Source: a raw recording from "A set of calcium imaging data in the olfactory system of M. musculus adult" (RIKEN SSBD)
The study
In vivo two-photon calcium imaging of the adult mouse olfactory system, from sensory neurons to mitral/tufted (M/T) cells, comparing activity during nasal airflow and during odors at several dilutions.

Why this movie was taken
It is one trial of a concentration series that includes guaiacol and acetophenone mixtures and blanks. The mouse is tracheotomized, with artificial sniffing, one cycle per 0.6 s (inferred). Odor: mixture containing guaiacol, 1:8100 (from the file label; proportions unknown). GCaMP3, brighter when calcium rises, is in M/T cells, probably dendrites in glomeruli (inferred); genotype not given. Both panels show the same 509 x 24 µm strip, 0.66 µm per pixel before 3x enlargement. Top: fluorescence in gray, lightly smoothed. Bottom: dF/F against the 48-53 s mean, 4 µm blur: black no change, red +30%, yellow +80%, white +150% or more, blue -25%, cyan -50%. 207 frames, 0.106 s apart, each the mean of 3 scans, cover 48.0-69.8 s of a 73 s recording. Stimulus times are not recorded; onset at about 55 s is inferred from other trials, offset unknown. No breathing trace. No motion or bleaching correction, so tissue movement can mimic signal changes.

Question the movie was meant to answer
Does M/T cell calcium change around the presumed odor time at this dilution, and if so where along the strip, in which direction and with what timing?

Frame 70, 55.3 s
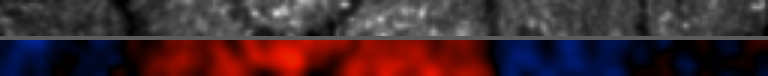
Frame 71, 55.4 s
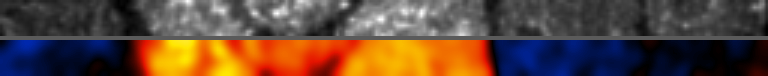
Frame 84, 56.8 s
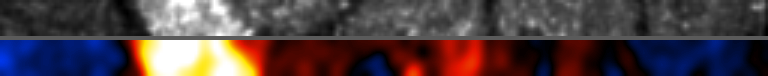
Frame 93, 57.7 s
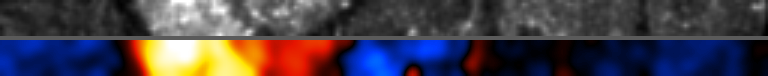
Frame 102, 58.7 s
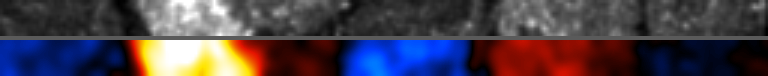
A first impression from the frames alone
Odor shifts the small glomerulus later in the sniff, and the new phase persists after the odor. Frames: before odor the small glomerulus opposes the central one, about 0.3 s apart. During the odor its peaks come about 0.15-0.2 s later in the 0.6 s cycle. From 67 s on, when central peaks return, it peaks only about 0.15-0.2 s before them, so the shift outlasts the probable odor by 5-8 s. The notes find the odor-period delay in three other odor trials but not in the blank. Known: M/T phase depends on the balance of sensory drive and inhibition. Inference: the airflow rhythm appears to be re-timed rather than only amplified, perhaps by a lasting change in local inhibition, lingering odor, or removal of an early inhibitory pulse normally set by the central glomerulus. Persistence after central recovery weakens the last option.

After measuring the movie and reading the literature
Odor shifts one glomerulus's sniff timing for seconds afterward
In one patch of one mouse's smell-processing brain area, four of four odor trials moved the calcium pulse about 0.2 s later in each 0.6-s artificial sniff, and after the odor the timing slid back over seconds, staying late to the end of the movie in three of the four.

What could not be tested comes first: there is no odor trace, no recording of this glomerulus's sensory terminals or inhibitory cells, and no later frame. The timing change is seen; its cause is not.

In clean air, the small glomerulus (C) and the central one (D) beat with the 0.6-s artificial sniff in opposite phase, 0.290 s apart. During odor D bursts and falls silent, while C beats more strongly and about 0.2 s later in four of four odor trials. In the one blank it does not. Sniff by sniff, C is later than any of its pre-odor sniffs in 24 of 24 odor windows and 37 of 40 post-odor windows; in the blank, 0 of 16.

After the probable offset near 61.3 s, inferred from D's second step in the blank, C slides back. In the last two seconds 0.128, 0.119 and 0.074 s remain in the three guaiacol-labelled trials and 0.003 s in the acetophenone trial. Twenty odor-free windows of that length never exceed 0.045 s. So the persistence is real in three of four trials, but it is a relaxing displacement, not a stable new phase. Two results are soft: on F's clock Gua100 keeps only 0.053 s, and on D's clock the acetophenone trial keeps 0.050 s.

Processing does not make it. Averaging three scans shifts a simulated phase by at most 0.007 s, changing the assumed period changes the result by at most 0.005 s, and motion is negligible. The excerpt ends before recovery in the guaiacol trials, so recovery times there are loose.

Release from D is unlikely: in three guaiacol trials D has over-recovered while C is still late. Fading of a fixed odor component predicts a straight return, but the path bulges in all three guaiacol trials; the acetophenone trial is mixed. In two trials the delay remains with C's size at baseline. I favour slow recovery of the balance between airflow drive and inhibition (about 45%, inference). Lingering odor is almost as likely (about 38%): E keeps a delay only after strong guaiacol, and B stays raised after two trials. A's prompt return and C's silence before restarting speak against it.

The nearest paper opened, PMC7378796, has mitral cells shifting phase during odor; PMC13066794 has long post-odor activity. What is left is the post-odor relaxation of sniff phase in one glomerulus of one mouse. The likely source, Iwata et al. 2017, and the 'afterimage' paper could not be read, so novelty is not established.

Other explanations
1) Lingering odor in mucus or tubing, about 38%. FOR: gradual shrinkage; B stays raised after Gua8100 and Acp2700; E's lasting delay only after the stronger guaiacol labels; C still raised in Gua8100. AGAINST: silence before C restarts; prompt recovery of A; in Gua100 and Gua300 C's mean and amplitude are at baseline while its phase is not. Not decidable here: proportions are unknown, and Gua8100 resembles Acp2700 more than Gua100.

2) Removal of an early inhibitory pulse set by D, about 5%. AGAINST: in 3/3 guaiacol trials D has over-recovered (19-31% against 14-17%) while C is still late. In Acp2700 C is back on the A clock while D is weak (6% at 67.8 s, against about 11%), but this half is softer: D's own phase is then off by -0.047 s, and C is +0.050 s on the D clock.

3) Mixture of cell groups in C (mitral and tufted) or an odor component whose own phase changes, about 8%. Indicator lag alone is unlikely: a single-pole lag cannot exceed 0.15 s (inference). Pixels look uniform but cells are not resolved.

4) Clock drift, motion, bleed-through or processing, about 3%. A, D and F clocks agree in direction; B peaks at 0.55 s and D is flat when C peaks at 0.20 s.

5) Cyclic ambiguity: 0.2 s later equals 0.4 s earlier. The return runs through the short side, favouring 'later'.

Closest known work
Nearest opened: PMC7378796 (passages). Same: mitral/tufted activity and calcium are sniff-locked, and mitral cells shift phase in excitatory odor responses. Differs: an advance, during odor. Left as new, in what I read: a whole-glomerulus delay that relaxes over seconds after odor.

PMC13066794 (opened passages): bulb OFF responses carry odor information long after offset and are anticorrelated with ON responses. Same: long aftereffect. Differs: ensemble activity, not sniff phase; here C restarts near its odor phase.

Iwata et al. 2017 (no PMC text; not opened): probable source; phase of the airflow rhythm and odor identity.

PMC3761593 (tried, not available): by title (reference in PMC4672005), odor representations persist as an 'odor afterimage'. Possibly the nearest result of all; untested.

PMC5719977 (opened passages): adaptation to 40-s background odor; no phase result in the passages read.

PMC4672005 (opened passages): mitral/tufted temporal profiles change with concentration and adaptation (abstract); no post-odor phase in the passages read.

PMC8059884 (abstract only): diverse inhalation-linked glutamate timing, a possible upstream origin.

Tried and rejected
Clock drift or wrong period (rejected). Sniff-locked motion (rejected). Bleed-through (rejected). Three-scan averaging (simulated phase error <=0.007 s). Chance window scatter (maximum 0.045 s in 20 odor-free windows). Fixed-phase fading component (disfavoured in 3/3 guaiacol trials, mixed in Acp2700). D-controlled inhibition (disfavoured). Persistence against odor strength: not usable, proportions unknown.

Measurements against my reading: the blank itself drifts -0.02 to -0.045 s on the A clock (opposite sign); Gua100 leaves only 0.053 s on the F clock; Acp2700 gives 0.003-0.050 s by clock; Gua8100 C is still enlarged; B's late phase differs from its (weak) baseline phase in Gua8100 and Acp2700, so not every other territory recovers. The blank is brighter, its mean image correlates 0.73 with the main movie, and D responds to switching in it.

